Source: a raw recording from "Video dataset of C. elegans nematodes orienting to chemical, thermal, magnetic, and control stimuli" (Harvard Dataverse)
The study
The authors filmed groups of wild-type C. elegans with a USB microscope in chemical, thermal or magnetic gradients and in control conditions, to compare migration strategies using tracked animal positions.

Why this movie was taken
It is experiment 3 of the no-stimulus control for the chemotaxis and thermotaxis assays, one of many recordings. Nominally 20-30 day-1 adult N2 worms were placed together in a droplet at the centre of a 10 cm agar square; they can crawl away only once it is absorbed, at an unrecorded time. There is no fluorescent marker: worms are small bright curves on grey and merge when clumped. Only the central ~36 mm is seen (roughly 56 µm/pixel, inferred), so worms may leave or re-enter. There are 360 frames, 5 s apart, about 30 min (inferred; no timestamps); body undulations are not resolved. Assays were randomly rotated. Processing subtracted a blurred copy of each frame and dimmed the static background by 70%, which also dims worms that stay put and leaves dark halos around clumps. Fixed grid lines, scratches and dark marks are taken to be plate features, reflections or pen marks of unknown meaning.

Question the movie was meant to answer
With no stimulus applied, when, how and in which directions, if any, do the worms move from the release point?

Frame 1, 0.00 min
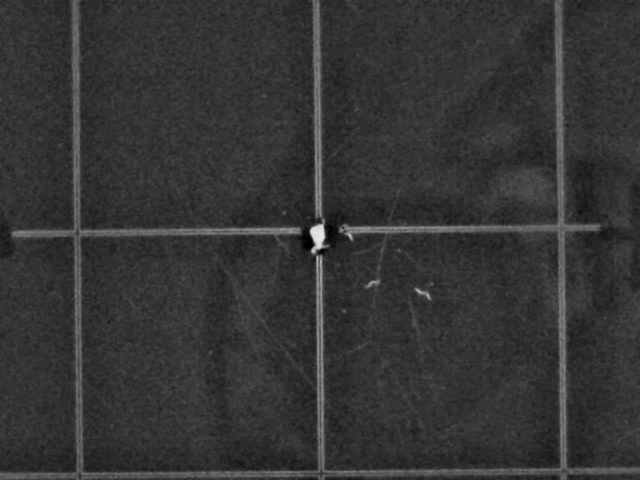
The system is a group of day-1 adult hermaphrodites, each about 1 mm long, released together on agar with no applied stimulus. From other work, a worm crawls by passing dorsoventral bends along its body: cholinergic motor neurons contract muscle on one side while GABAergic neurons relax the other, and command interneurons choose forward or reverse. Off food, worms typically search locally with frequent reversals and sharp turns, then make longer runs. Sensory neurons bias this walk in a gradient. Here the control asks when worms leave and whether their headings scatter or share a direction without an imposed cue.

Most of the group still appears confined at the release point, packed into one merged mass from which only thin projections, probably heads or tails, stick out. Surface tension in the droplet is probably holding them, since swimming worms rarely break a liquid edge, but the frame cannot show whether liquid remains. Three worms already lie apart: one just beside the clump and two roughly 4 and 7 mm away, their bodies bent in crawling postures. All three are on the same side of the clump, but three worms cannot establish a bias; they may have escaped early or been deposited outside the droplet. A single frame shows no speed or heading.

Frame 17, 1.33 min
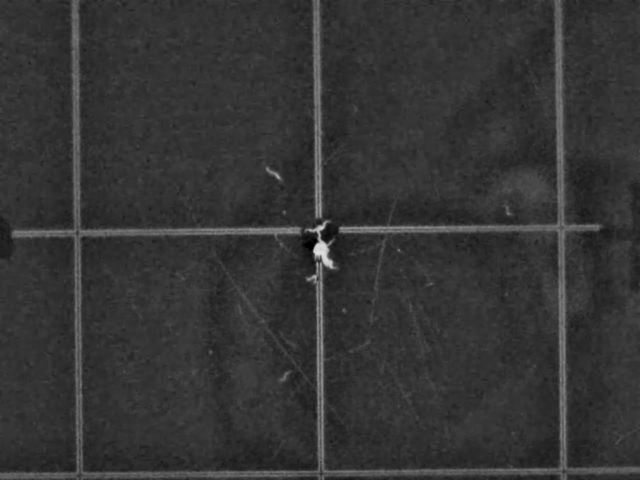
The packed group is loosening into crawling animals, and the first leavers are scattering. Whole bodies now separate from what was a solid mass, and the remaining clump has shifted somewhat and sends out long projections. The liquid is probably thinning or soaking in, so surface tension no longer traps the worms and their bends can push against the agar.

Two worms left in widely different directions, roughly 130° apart. One is now about 5 mm from the clump, and the other about 8 mm away, having covered roughly 0.2 mm/s, a normal crawling speed. A third has just emerged near the second's route.

Of the early leavers, one went outward and then curved round, and another appears to have turned back and rejoined the clump. This fits local search with reorientations, although reversals cannot be seen directly. The one-sided start has not persisted, but these few worms cannot show whether headings are random.

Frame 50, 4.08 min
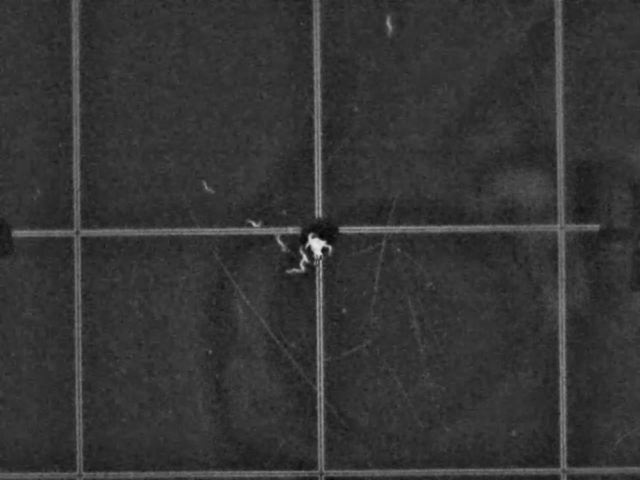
Worms are leaving the clump one or two at a time, and those already free alternate long runs with sharp reorientations. One leaves the clump and runs along a smoothly bending path to about 14 mm away, then turns back in the last 10 seconds, while another sweeps a wide arc around the clump at roughly 0.2 mm/s. A third heads outward, turns back and then away again, probably leaving the view. Near the clump, one worm bends into a tight U, a posture consistent with an omega turn, in which strong head and neck bending swings the animal onto a new heading.

By now most nearby leavers lie on one side of the clump, two of them nearly end to end. A shared exit through a drier edge, or contact between worms, could explain this without any distant cue. The remaining worms are still bunched, with bodies protruding in changing directions. N2 worms aggregate little in other work, so residual liquid is probably holding them rather than social attraction.

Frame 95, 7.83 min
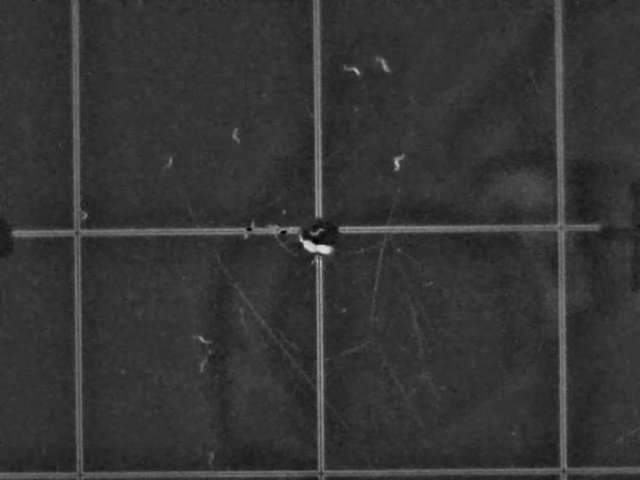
The worms are still leaving gradually, but those already free now travel in many directions, as expected when no gradient steers the turns. About ten lie apart from the clump, several 10-13 mm away. The earlier concentration of leavers on one side has broken up: worms crossed every sector around the release point during this interval, which supports a local exit effect over a distant cue. The present frame has none in one sector, but that is a snapshot of few animals in a cropped view.

Some outward runs last a minute or more at roughly 0.1-0.2 mm/s. Other worms probably swing back inward, although crossing paths make identities uncertain.

The remaining worms have changed from a branching mass to a smoother, elongated band with fewer protruding bodies, and a single worm lies apart beside it. Capillary forces in a shrinking film of liquid could line them up along its edge, but the film itself is not visible. Body contact could also keep them together.

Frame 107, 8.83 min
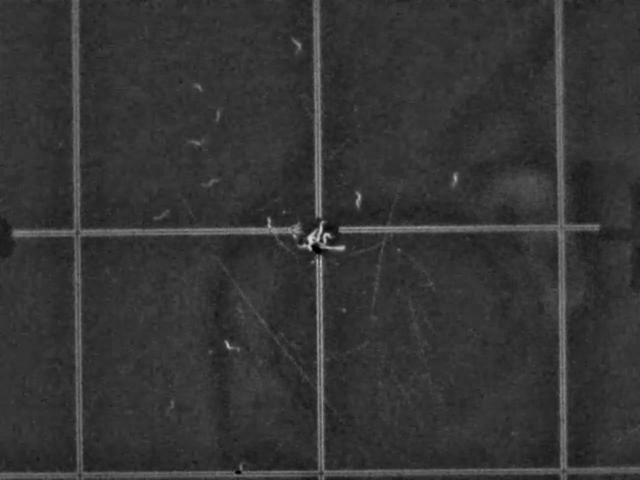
The remaining worms are pulling apart again. Within about 30 seconds the smooth band opened into a branching group, with single bodies reaching out in several directions. This corrects my earlier suggestion of a film progressively lining them up: the band was a passing arrangement. Most bodies now bend independently, probably because less liquid binds them, though collisions between crawling worms could also stir the group. One straight body is the exception, holding the same place at the group's edge since about 8.4 min.

One worm left near 8.2 min and ran outward on a gently curving path for roughly 7 mm at about 0.17 mm/s, an ordinary forward run. Others do not simply disperse: two worms came back toward the clump together. One of them swung sideways and then doubled back, while the other probably rejoined the clump. Such returns fit local search off food.

About half of the dozen free worms occupy one sector, and the diagonally neighbouring area beyond the release point on the opposite side stays empty. Shared exits could cause this imbalance; so few animals cannot establish a directional preference.

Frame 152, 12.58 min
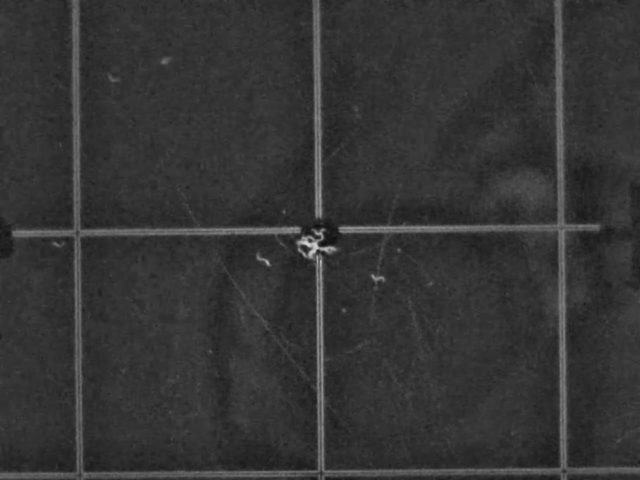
The free worms have mostly moved beyond the view, while the remaining group stays active but releases few animals. Visible free worms fall from about a dozen to five. The cluster in one sector thinned as its members reached the edge, then worms reappeared there, so some probably turned back.

One worm, probably the same individual throughout, stayed within about 10 mm of the clump. It crossed the sector empty at 8.83 min, doubled back, then covered about 7 mm in 35 seconds, near 0.2 mm/s. That earlier gap therefore needs no directional cue. The repeated turns fit local search still under way in this animal.

The clump contracted, opened into separately bent bodies, shifted and gathered again, now with bodies enclosing a gap. This weakens my reading at 8.83 min of steady release as liquid disappears. Most worms can bend and rearrange, yet few escape; leftover moisture, contact, or bacterial residue that promotes dwelling could hold them. The straight body at the clump's edge, about 1 mm long, stayed in nearly the same place throughout while neighbours came and went. At least one animal is therefore probably not crawling at all, whether weak, injured or quiescent.

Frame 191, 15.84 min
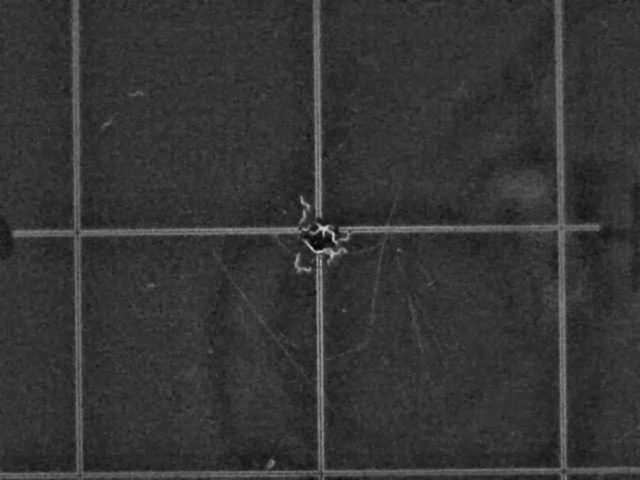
The mobile worms have spread from a compact knot into a loose ring of bent bodies and pairs, but few have clearly gone. Whole animals now lie up to about 2 mm from the centre, several touching end to end, and the chains regroup on different sides within half a minute. Two worm-sized bodies take no part: they meet in a shallow V along one edge of the dark centre and have barely shifted, one since about 8.4 min and the other since about 12 min. The dark centre was already round and dark when the clump lay beside it, so it is probably a fixed mark, deepened in one spot by processing.

Animals as mobile as the rest are unlikely to be trapped in a droplet, which weakens my earlier reading of liquid as the main restraint. Frequent turning in local search, contact, residual bacteria, or capillary attraction between wet bodies could keep them close; the two still bodies may be injured, quiescent or stuck.

One worm, about 3.5 mm out at 12.58 min, ran on outward at about 0.23 mm/s, reaching 8 mm within 20 seconds. Another, 4 mm out on the other side, came in and skirted the group within about 3 mm. Nearly every sighting beyond 4 mm lies in one half of the plate, opposite where the first three worms lay, but repeated visits by a few animals could produce that without a cue.

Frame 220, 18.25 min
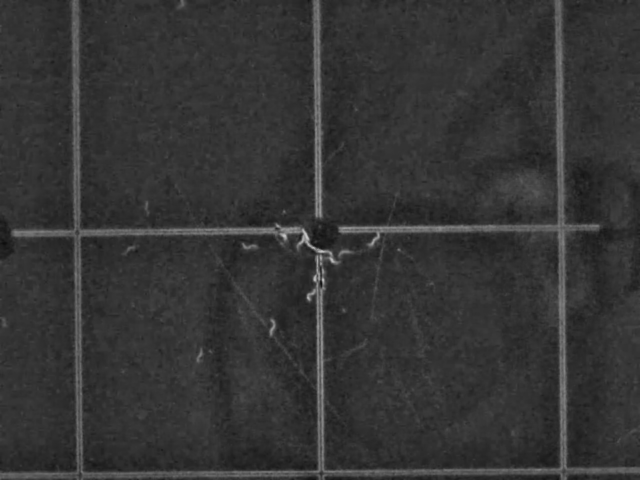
The mobile worms are dispersing again, making excursions while others stay in contact. Around 17.4 min three worms were 2-4 mm out on one side; 25 seconds later that area was empty. One probably ran farther out, and the others probably rejoined the group. Then two worms left in similar directions, covering about 3 and 5 mm in 25 seconds, ordinary forward-run speeds. About eight worms now lie apart from the core.

The ring has collapsed, leaving a chain along one edge of the central mark. Its core is the two nearly motionless bodies, now lying end to end, while other worms join and leave. The chain therefore need not mean that worms are following a moist rim, residue or uneven agar there; they may simply be touching animals that do not crawl.

Beyond 4 mm, about 99% of sightings since 15.84 min again lie in the same half of the plate. A local exit effect and the same few animals returning remain plausible, but a skew this consistent makes an uncontrolled cue hard to set aside.

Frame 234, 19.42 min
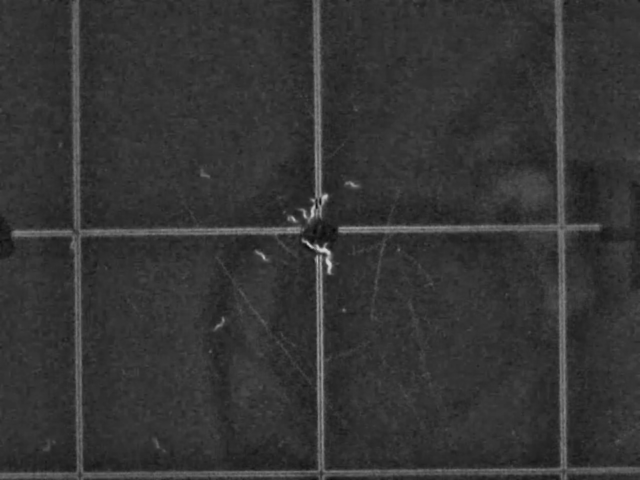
The mobile worms are shifting to the far side of the mark, and one leaves from there, while the nearly motionless bodies keep their place on the near edge. Around 18.7 min bodies hooked round the mark's near edge. By 18.84 min some lay along the far edge, and over the next half minute they strung outward from it. One has since broken free there, moving roughly 1.5 mm in 10 seconds, an ordinary forward run. This exit shows that the far side is open to them, and favours chance exits or worms following neighbours. It does not offset the skew, because every sighting beyond 4 mm in this interval lay in the half occupied before.

Excursions remain reversible. Two worms that had gone out beyond the chain were missing from that area within 10 seconds at 19.0 min and probably rejoined it. Farther away, one worm apparently lingered within a few millimetres for about 45 seconds, its body briefly compact, consistent with a sharp turn. Repeated turning off food would return worms to the group without attraction, but contact or residue could also hold them.

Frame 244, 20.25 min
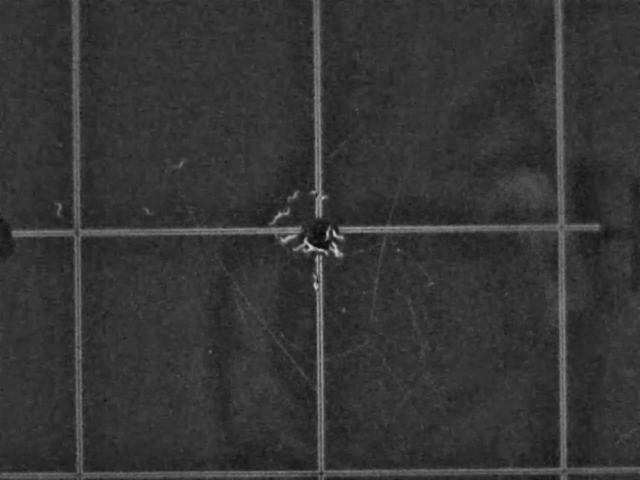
The worms around the release point have loosened into separately bent bodies and pairs, while wandering animals keep coming back. At 19.59 min several bodies lay across the dark mark itself, so it is no barrier. By now worms are strung round most of its rim, so their gathering on the far side was only a passing arrangement.

Two nearby excursions apparently ended at the group: one worm came in along a fairly direct path at roughly 0.25-0.3 mm/s, and another circled within about 4 mm before merging. A third ran past the group without joining it, stalled briefly around 20 min, then turned onto a new heading. A fourth probably went outward and swung round in a wide arc, now heading inward.

These mixed courses favour undirected search over attraction to the group. Every worm beyond 4 mm still lies in the same half of the plate. Some got there by curving or passing through, so position alone does not show a shared heading, though it does not exclude a bias in where runs carry them.

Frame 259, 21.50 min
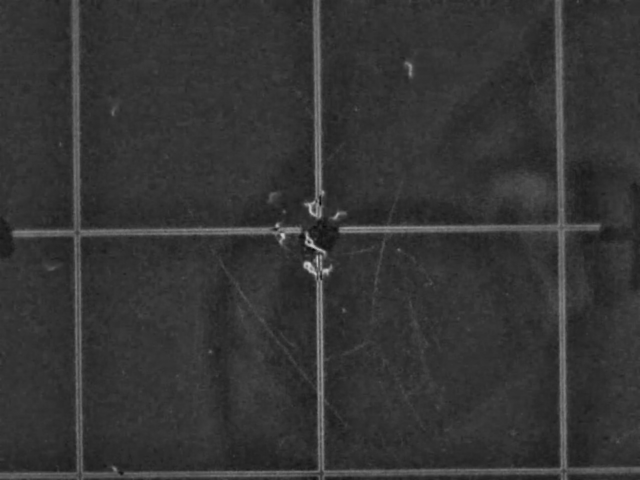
The worms near the release point keep splitting and regrouping, while the wanderers turn back often enough to stay within reach. A pair of worms strung out 2-3 mm from the core at 21.1 min had left that spot 15 seconds later and probably rejoined. Small clusters now lie around and across the mark. Two have tight loops, which could be deep turning bends or overlapping bodies.

One distant worm apparently came in at 0.2-0.25 mm/s and reached the group by about 20.8 min. Another approached, then doubled back outward before reaching it. A third appeared beyond the group, ran about 5-6 mm one way, turned round and is now heading inward. It crosses a sector that held no distant worms at 20.25 min, so that sector is not avoided outright, but one visitor changes the overall skew little.

Repeated, differently timed reorientations fit undirected search. Probably the worms' own turning circuits trigger them without external guidance, but returns alone cannot rule out contact or residue retaining the group.

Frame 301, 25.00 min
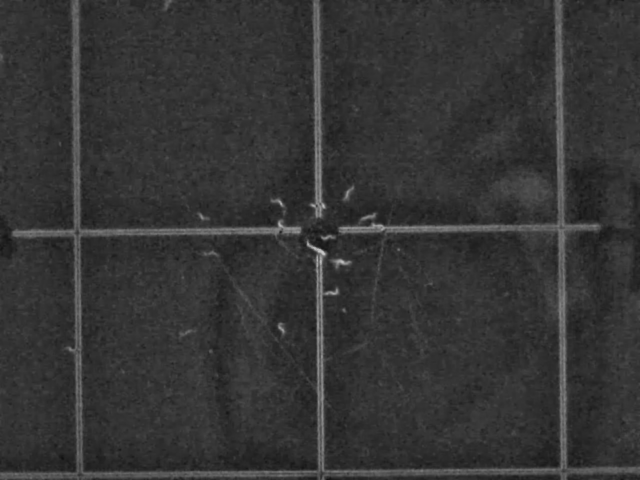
The remaining worms have largely come apart, now crawling as separate animals rather than a touching group. At 24.4 min several bodies were still gathered around the mark; 35 seconds later most lay singly, bent in crawling postures, with about eight within 4 mm of the centre and spread all round it. Three lie on the side that has mostly lacked worms. Worms close to the group therefore enter that side freely, but beyond about 4 mm it is still empty.

Returns continued. One distant worm changed course near 22.7 min, headed inward at about 0.1 mm/s and probably reached the group by 23.8 min, while another moved outward at a similar rate. Clumping and dispersal therefore look reversible, probably because frequent turns keep bringing worms back into contact; this loosening may not last.

One body on the mark's rim stays put while its neighbours leave. It is a little over 1 mm long, has kept this place since about 16 min and lay slightly differently before then, so it is a worm that hardly moves rather than a scratch. Injury, death or quiescence could explain it.

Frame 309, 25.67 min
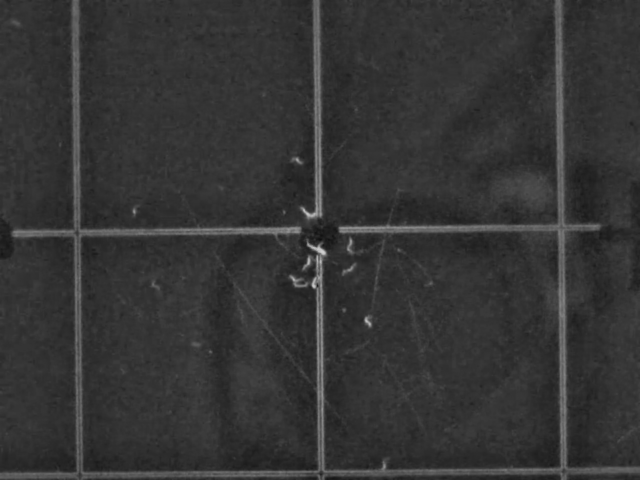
The worms near the release point have briefly regathered, as expected if frequent turning keeps bringing them into contact. They converged on the mark and formed a short line across it by 25.6 min; 5 seconds later most of the mark was bare, with several bodies, some touching, about 1.5-3 mm out on one side. Such quick turnover argues against liquid trapping them.

Wanderers seem to choose independently. One came in about 4 mm in 20 seconds and probably joined the group, while two nearby approached, turned, and ran outward at roughly 0.25 mm/s. Attraction to the group alone would not readily explain those turnbacks.

One worm ran outward about 2 mm in 10 seconds on the previously sparse side, reached 6 mm, then stalled with a compact body, possibly during a sharp turn. Another lies about 13 mm out on that side. It is therefore no longer empty beyond 4 mm, although most distant worms remain in the opposite half.

The motionless worm on the rim did not move when bodies crossed or touched it. Healthy worms usually respond to touch by moving off, so this animal is probably impaired or unusually quiescent.

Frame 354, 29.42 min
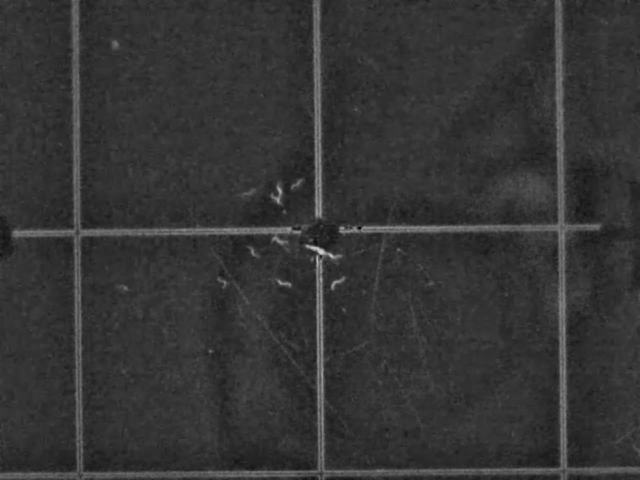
The worms near the release point now live mostly as single crawlers whose contacts form and break quickly. They gathered at the mark's rim around 27.5 min, on another flank by 28.2 and partly on a third by 28.8. By 29.4 min about ten were scattered within roughly 6 mm, mostly singly. Such shifting meetings suit chance encounters between turning animals better than trapping.

In other work, local search gives way to longer runs after roughly 15 minutes off food (PMC4358340), though only about half of worms show a clear switch (PMC12310198). Here many worms still linger, so their turning may simply decline slowly, or bacterial residue, moisture or contact may be prolonging it; individuals may also exchange unseen.

Headings near the centre remain mixed. The worm that crossed the sparse side turned back at about 6 mm and was near the group by 26 min. A second then came in on that side from about 13 mm out, covering roughly 11 mm in 40 seconds, a sustained inward run. Even so, 93% of sightings beyond 4 mm lie in the opposite half, so an uncontrolled bias cannot be dismissed.

The motionless worm on the rim has tilted by a few degrees since 26 min, through slight movement of its own or pushing by neighbours.

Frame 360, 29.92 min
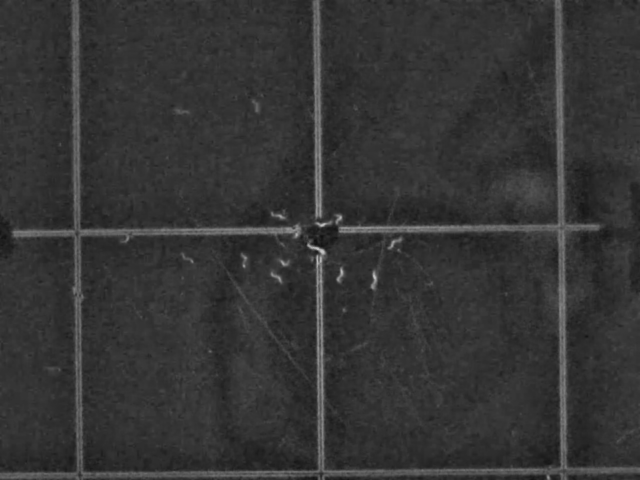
The worms near the centre end the recording still switching between outward runs, turns and brief contact, without a common heading. Two left the centre almost in tandem, then diverged: one bent sideways at about 0.25 mm/s while the other ran on at about 0.2 mm/s. A shared exit path therefore did not bind them to a shared direction. On the previously sparse side, two worms met, moved outward in contact for roughly 15 seconds, then separated, one onto a very different heading. Another went out about 4.5 mm, turned round and headed inward.

Several bodies bunched at the mark's rim around 29.6 min but lay mostly singly 15-20 seconds later, supporting transient encounters. The motionless worm again stayed put.

Turning circuits could sustain this search without a cue, but about four in five sightings beyond 4 mm still lie in the usual half of the plate. Mixed headings near the centre do not exclude a bias that shows only over longer runs. Off-view worms also leave overall dispersal unmeasured.

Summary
Adult worms crawl by passing dorsoventral bends along the body. In other work, worms off food first search locally, with frequent reversals and turns, then make longer runs.

Here most worms began packed at the release point, with three apart (0 min). The pack was loosening by 1.33 min, probably as liquid soaked in, and worms left one or two at a time. About ten were free by 7.83 min and a dozen by 8.83 min. They made runs of roughly 0.1-0.25 mm/s, broken by turns and returns. Visible free worms fell to five by 12.58 min, mostly because they left the view.

The remaining mobile worms opened into a ring (15.84 min) and kept regrouping; by 25 min they were mostly single crawlers, which met briefly and parted until the end. The chain at 18.25 min was built on two nearly motionless bodies. Liquid may explain the early confinement but not the late lingering of mobile worms. Turning that brings worms back into contact is the simplest explanation, though residue, moisture or contact could contribute.

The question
The movie answers this partly. Visible departures began within the first 1.33 min and continued gradually, though droplet absorption was not recorded. Worms moved by runs, sharp reorientations and returns. They crossed every sector between 4.08 and 7.83 min, and headings near the centre were mixed at 25.00 and 29.92 min.

Farther out, the distribution was strongly one-sided. Between 12.6 and 20.25 min about 99% of sightings beyond 4 mm lay in the half of the plate opposite the first three worms, and roughly 80-90% did so afterwards. Worms reached that edge of the view on about 20 occasions, against four at the opposite edge. Over the whole recording about 79% of sightings 4-12.5 mm out fell in the fullest half, compared with 53-64% in three sibling controls and 88% in one diacetyl gradient. Repeat visits by few animals could exaggerate this, and one sibling control was briefly as skewed, but an uncontrolled cue is a serious possibility. Reversals and body undulations were not resolved.

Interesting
1. Spread was lopsided without an applied stimulus. The cue, if any, is unknown: stray odour, temperature or agar moisture could act, since N2 worms prefer drier agar (PMC4759535). I am fairly sure of the skew but not of its cause, because individuals recur. Rotate plates by 180° between runs, map moisture and temperature, and count each tracked worm once.

2. Many worms lingered or returned for 30 min, beyond the roughly 15 min typical of local search (PMC4358340). Sibling controls also kept worms near the release point, whereas the diacetyl plate largely emptied, so this is common in these assays. Only about half of tracked worms show a clear switch in other work (PMC12310198); residue or contact may also prolong turning. Compare extra-washed with lightly washed animals and single with grouped releases.

3. One worm-sized body has held its place on the mark's rim since about 16 min, and a second lay still beside it from about 8.4 min until roughly 19 min. Both shifted slightly, so they are worms rather than scratches; injury, death, quiescence or sticking could explain them. Confidence is high that they are worms, low on why. Film them at higher magnification and prod them.

